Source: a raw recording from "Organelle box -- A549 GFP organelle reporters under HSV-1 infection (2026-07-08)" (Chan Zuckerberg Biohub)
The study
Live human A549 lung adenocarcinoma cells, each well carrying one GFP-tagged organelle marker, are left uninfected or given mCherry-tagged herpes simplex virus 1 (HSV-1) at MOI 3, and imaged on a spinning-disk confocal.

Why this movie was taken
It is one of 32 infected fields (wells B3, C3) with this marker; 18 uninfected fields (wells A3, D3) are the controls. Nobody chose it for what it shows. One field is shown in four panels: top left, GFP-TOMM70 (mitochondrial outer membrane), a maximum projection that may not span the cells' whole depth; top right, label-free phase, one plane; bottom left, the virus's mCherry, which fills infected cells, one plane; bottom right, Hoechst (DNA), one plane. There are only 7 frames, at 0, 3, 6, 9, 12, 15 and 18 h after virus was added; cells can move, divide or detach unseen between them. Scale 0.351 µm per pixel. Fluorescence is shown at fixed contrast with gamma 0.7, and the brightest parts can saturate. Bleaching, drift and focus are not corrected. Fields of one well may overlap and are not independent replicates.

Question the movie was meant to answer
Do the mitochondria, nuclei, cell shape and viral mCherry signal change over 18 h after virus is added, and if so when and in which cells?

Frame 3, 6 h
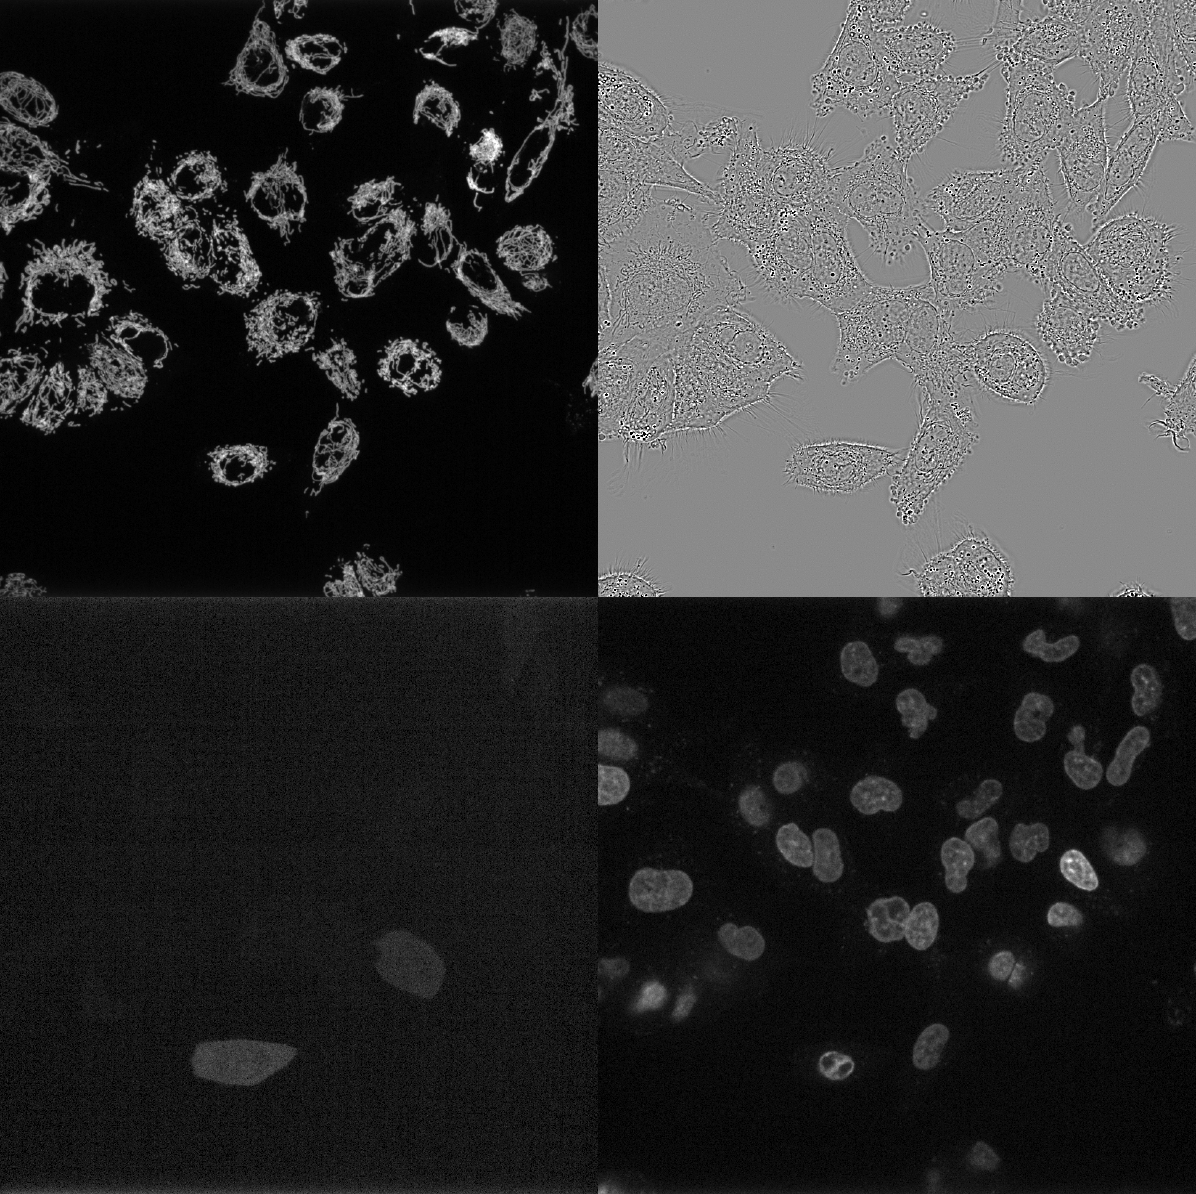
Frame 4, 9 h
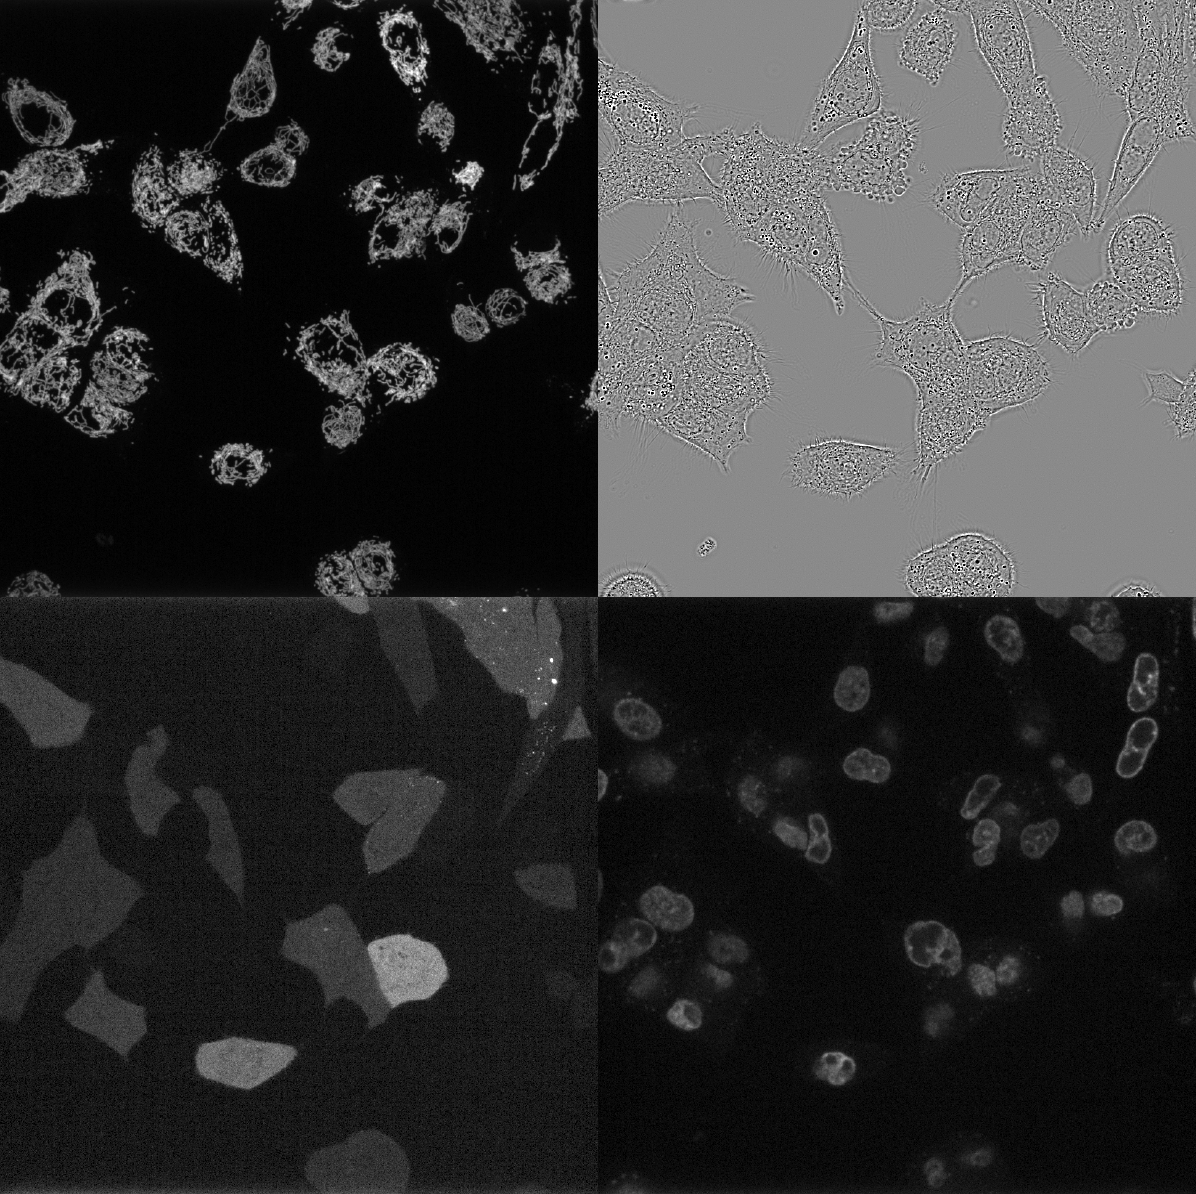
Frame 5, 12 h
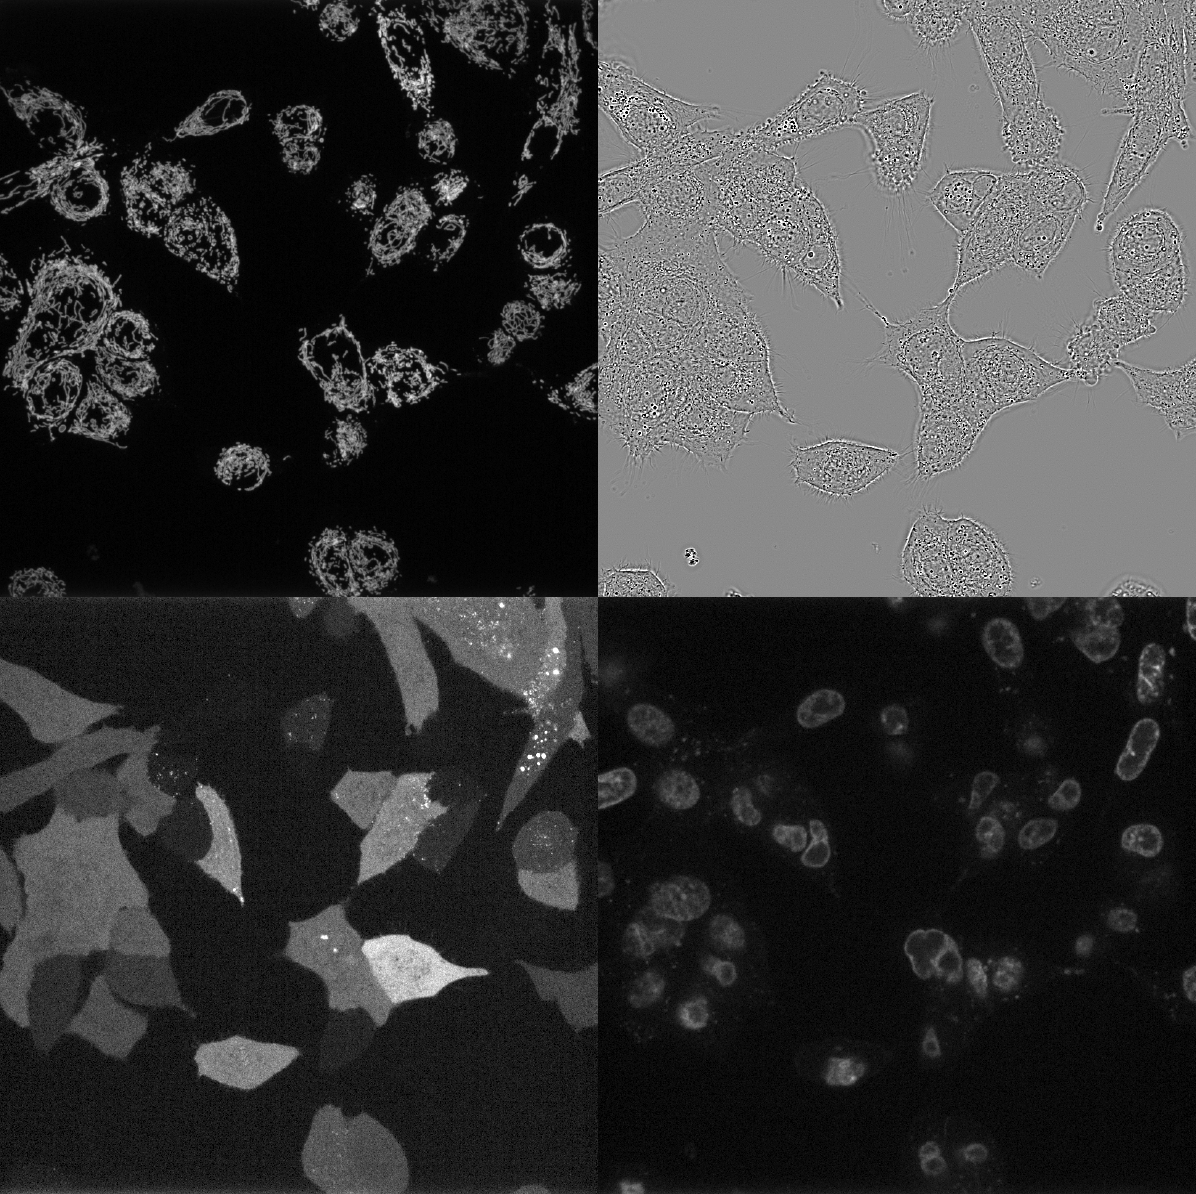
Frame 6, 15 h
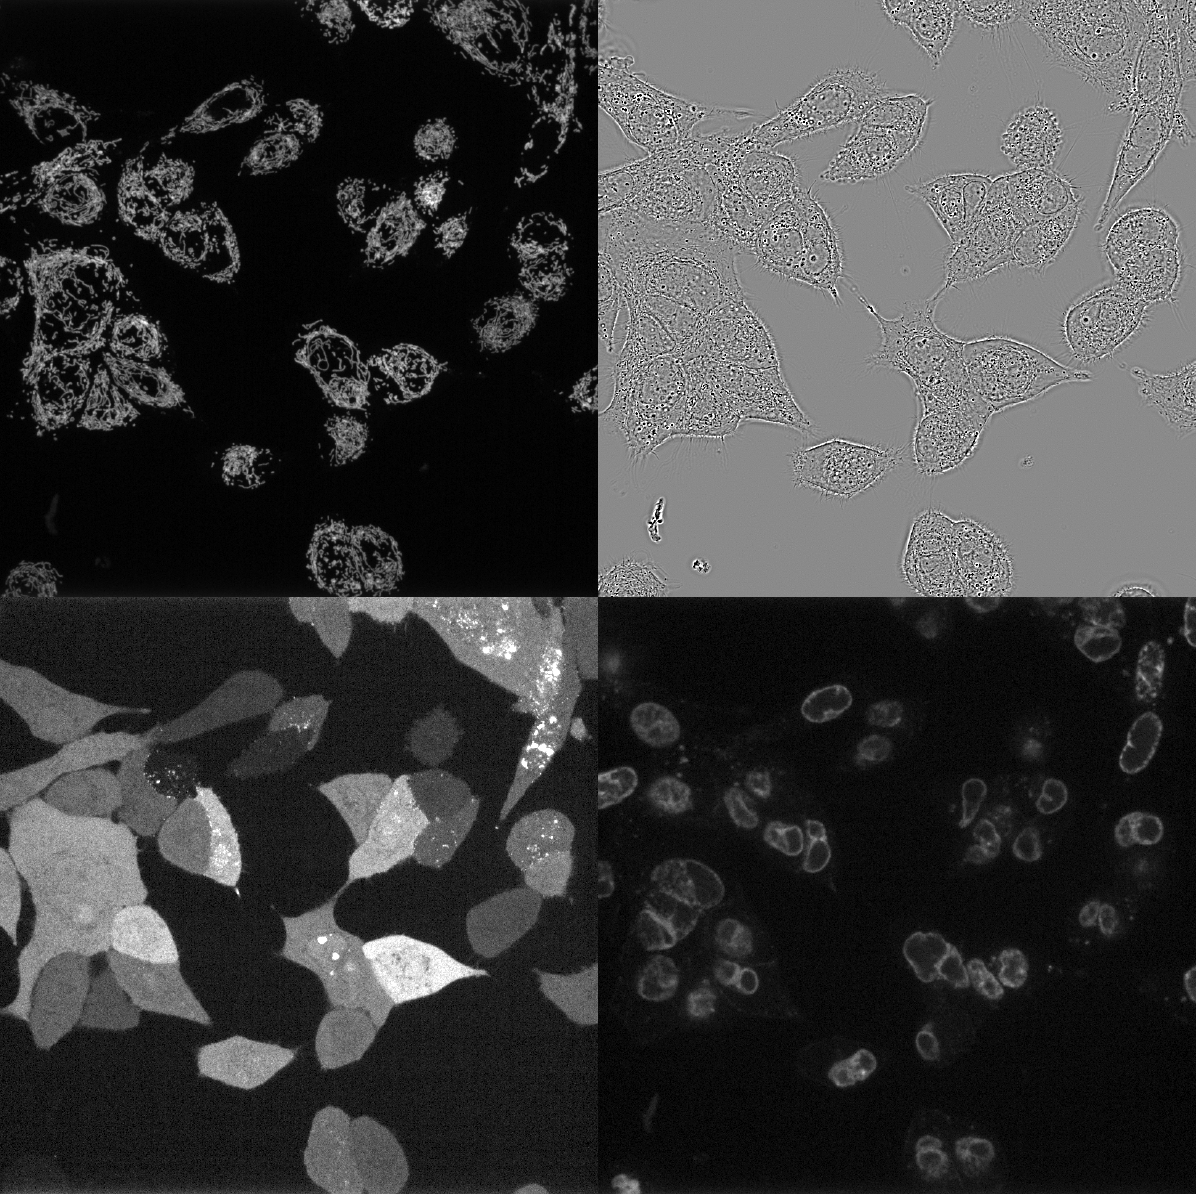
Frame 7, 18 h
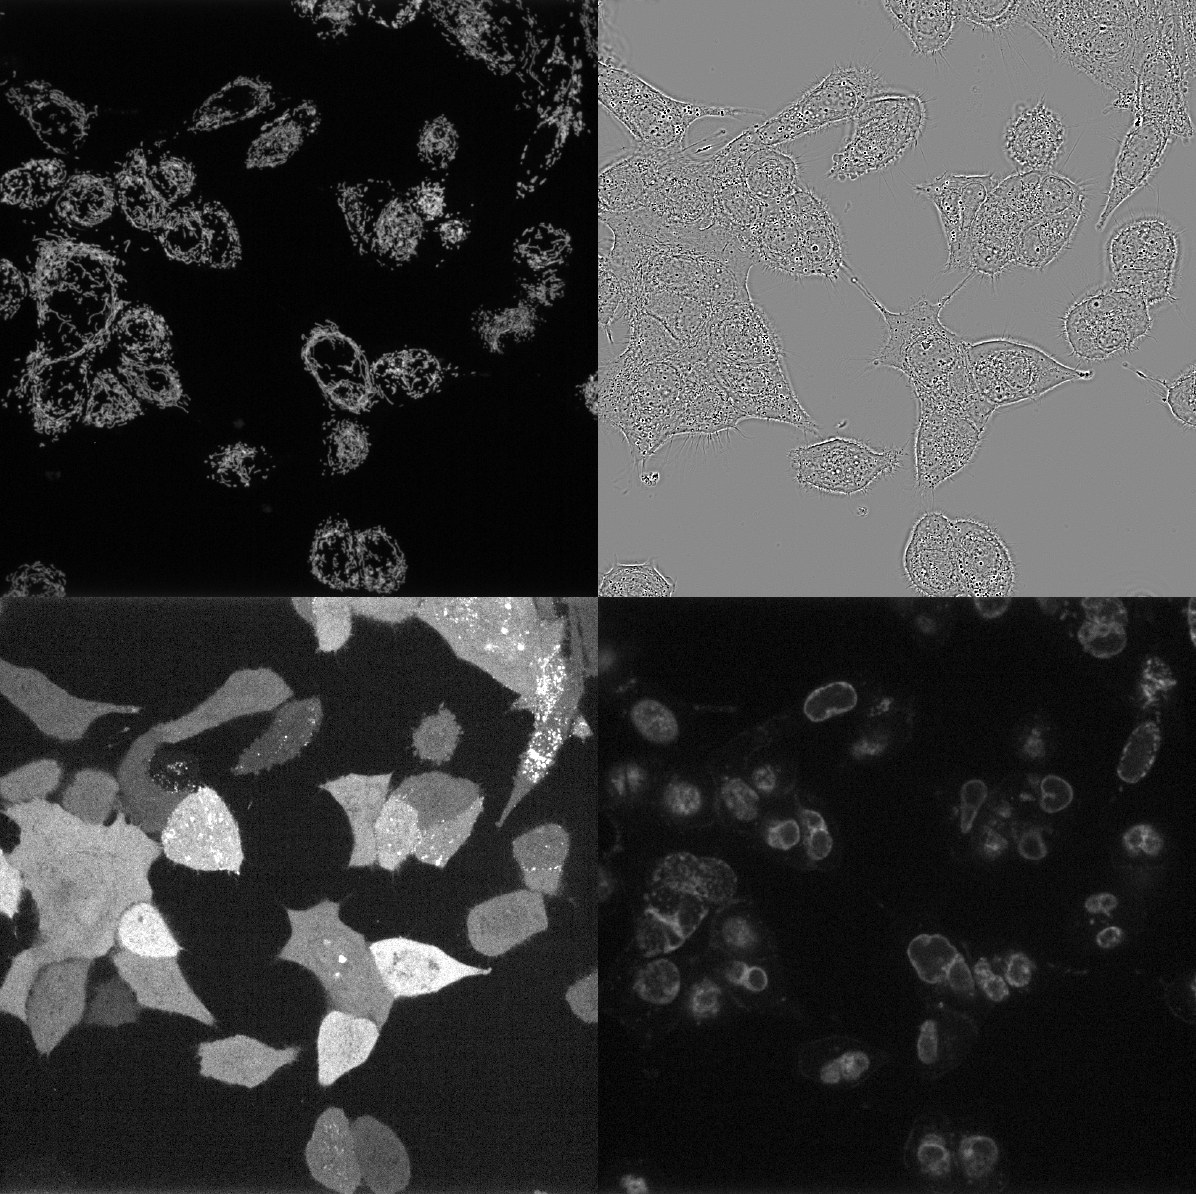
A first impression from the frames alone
A sharp mCherry step between two infected cells disappears within 3 h, as cytoplasmic mixing would produce. Frames: the two cells keep a crisp boundary at 12 and 15 h, then form one rounded, evenly bright, granular profile at 18 h, with separate nuclei in Hoechst. Knowledge: HSV-1 glycoproteins (gB, gD, gH/gL) can fuse cells, but most wild-type strains cause little fusion in many epithelial lines. Inference: fusion of cells at different infection stages would pass viral proteins to a late starter at once. The dimmer cell could also have risen quickly, or the bright one could have slid over it. The merged level is not clearly intermediate here, so this case is weaker on mixing than the pair near the top.

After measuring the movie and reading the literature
Two herpes-infected cells may have become one
Between 15 and 18 hours after herpes virus was added, the sharp brightness border between two touching infected lung cells vanished, as in 3 of 29 such borders checked; the cells may have fused, but no test here could show that the membrane between them was gone.

The tests that would settle this cannot be run: there is no membrane label, mCherry z-stack, finer time sampling or fusion-defective virus.

Seen. Two A549 cells touch. At 12 and 15 h after HSV-1 was added, a bright granular crescent curves around a dimmer cell with a sharp edge. At 15 h their medians are 619 and 286; at 18 h one outline holds both nuclei, 650 on the left and 706 on the right. The strongest internal step falls from 2.03 to 1.13, as uniform as single cells in that frame, 1.06-1.16. The first reader's observation holds.

How often. Of 29 stepped borders chosen by hand in four infected movies, 3 became seamless by eye, 1 was equivocal and 25 kept a border. All 3 lie in well C3; the two fields from well B3 gave none. The count is rough, unblinded and not independent.

For fusion. The step is lost, and granules that were mainly in the crescent (13.1 against 2.8 per 1000 px) lie on both sides at 18 h (11.1 and 9.6), while four single cells have 1.6-4.0. This holds at three of four cut-offs and weakens at the most permissive.

Against. The merged cell is slightly brighter than its brighter parent, not intermediate, so mixing alone does not explain it. The dim cell was already climbing, and a separate cell rose from 270 to 670 over the same interval. In C_3_7 another pair lost its step between 12 and 15 h yet kept a border, so catch-up does equalise neighbours. My seam measure finds none in the focal cell (0.14; single cells 0.10-0.23; visible borders 0.25-0.31), but gave only 0.15 for that same control pair at 15 h, so it can miss a membrane. The second vanished step, in C_3_7, shows no granule transfer.

Could the data form produce it? mCherry and Hoechst are single planes, so overlap or a changed section could hide a boundary (about 13%). The left nucleus is sharp in the 18 h slice with mCherry at its surroundings' level, which argues against this but weakly. The GFP maximum projection was not used as evidence. Gamma, saturation and field-wide focus do not explain it, because most steps persist in the same frames. Three-hour gaps hide the event itself.

I put fusion at 55% and catch-up at 30%. The cause, including viral glycoproteins, is untested. The record has no paper and no strain name. HSV-1 fusion is known, rare in ordinary infection and strain dependent; the nearest paper opened, PMC10675736, reports sparse fusion by one isolate in an assay that fixed Vero cells. What is left is a live, unequal pair in A549 cells, an expected consequence of known fusion if that is what it is.

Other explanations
1. Catch-up by the dimmer cell without fusion, about 30%. For: it was rising about fivefold per 3 h; another cell in this field went 270 to 670 in the same interval, about the rise needed; pair 223/233 in C_3_7 equalised while keeping its border; infection onset can vary by over 3 h between cells (PMC5671993). Against: needs a matched level, no visible border and new granules within the same 3 h; in a small check, none of 24 pairings of 4 fast-rising cells with 6 others matched within 16% at 18 h (few cells).
2. Overlap or a change of optical section, about 13%. For: mCherry is one plane, and a curved phase line lies inside the right edge at 15 and 18 h. Against: the left nucleus stays sharply rimmed in the 18 h Hoechst slice with mCherry 657 against 667 around it. Weak, since the planes of the two channels are assumed equal.
3. Saturation, gamma or field-wide focus artefact: under 2%; 25 of 29 stepped borders persist in the same frames.

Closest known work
Nearest opened: PMC10675736 (keyword passages). HSV-1 strain HB94 strongly fuses cells, strain HN19 gives only a small portion of membrane fusion. Same: HSV-1 fusion can be sparse. Differs: syncytium assay in fixed Vero cells, ZO-1 stain, MOI 0.01. Left as new: only a live view of an unequal infected pair becoming evenly bright in A549 cells, if it is fusion.
PMC5962101 (keyword passages): cell fusion rarely occurs in HSV-1 infection; salubrinal or syncytial mutations induce it through gB, gD, gH/gL and accessory proteins. Same: the likely mechanism. Differs: drug or mutant driven, fixed cells.
PMC13556964 (review, passages): syncytium-forming HSV-1 genes and tumour therapy; no matching passage on A549.
PMC5671993 (passages): mCherry HSV-1 time lapse, onset varies by over 3 h; supports catch-up.
PMC7948757 (passages): dual-colour HSV-1 reporter; matches for fusion are not cell fusion.
PMC3698045 and PMC5977213, opened: no matching passage on cell fusion.
PMC4431828 (not opened; abstract start): VZV proteins transferred into axons.

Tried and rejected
Integrated-intensity budget: x1.38 focal, x1.23 C_3_7, x1.15 main top; not discriminating, since most unpaired cells span 0.9-2.8 and sections are not volumes.
Phase boundary: too textured to decide.
Mitochondria: both cells carry the same GFP, so no mixing test.
Nuclear imprint in mCherry: nearly equal, weak; right-nucleus segmentation failed and is not used.
My first draft used a visible seam in one control pair as a strong contrast; the quantitative version overlaps with single cells and is now neutral.
Misplaced patches not used: main top pair and C_3_7 12 h points in a check/209 and 172/233 in a check, reference cell 191 in a check.

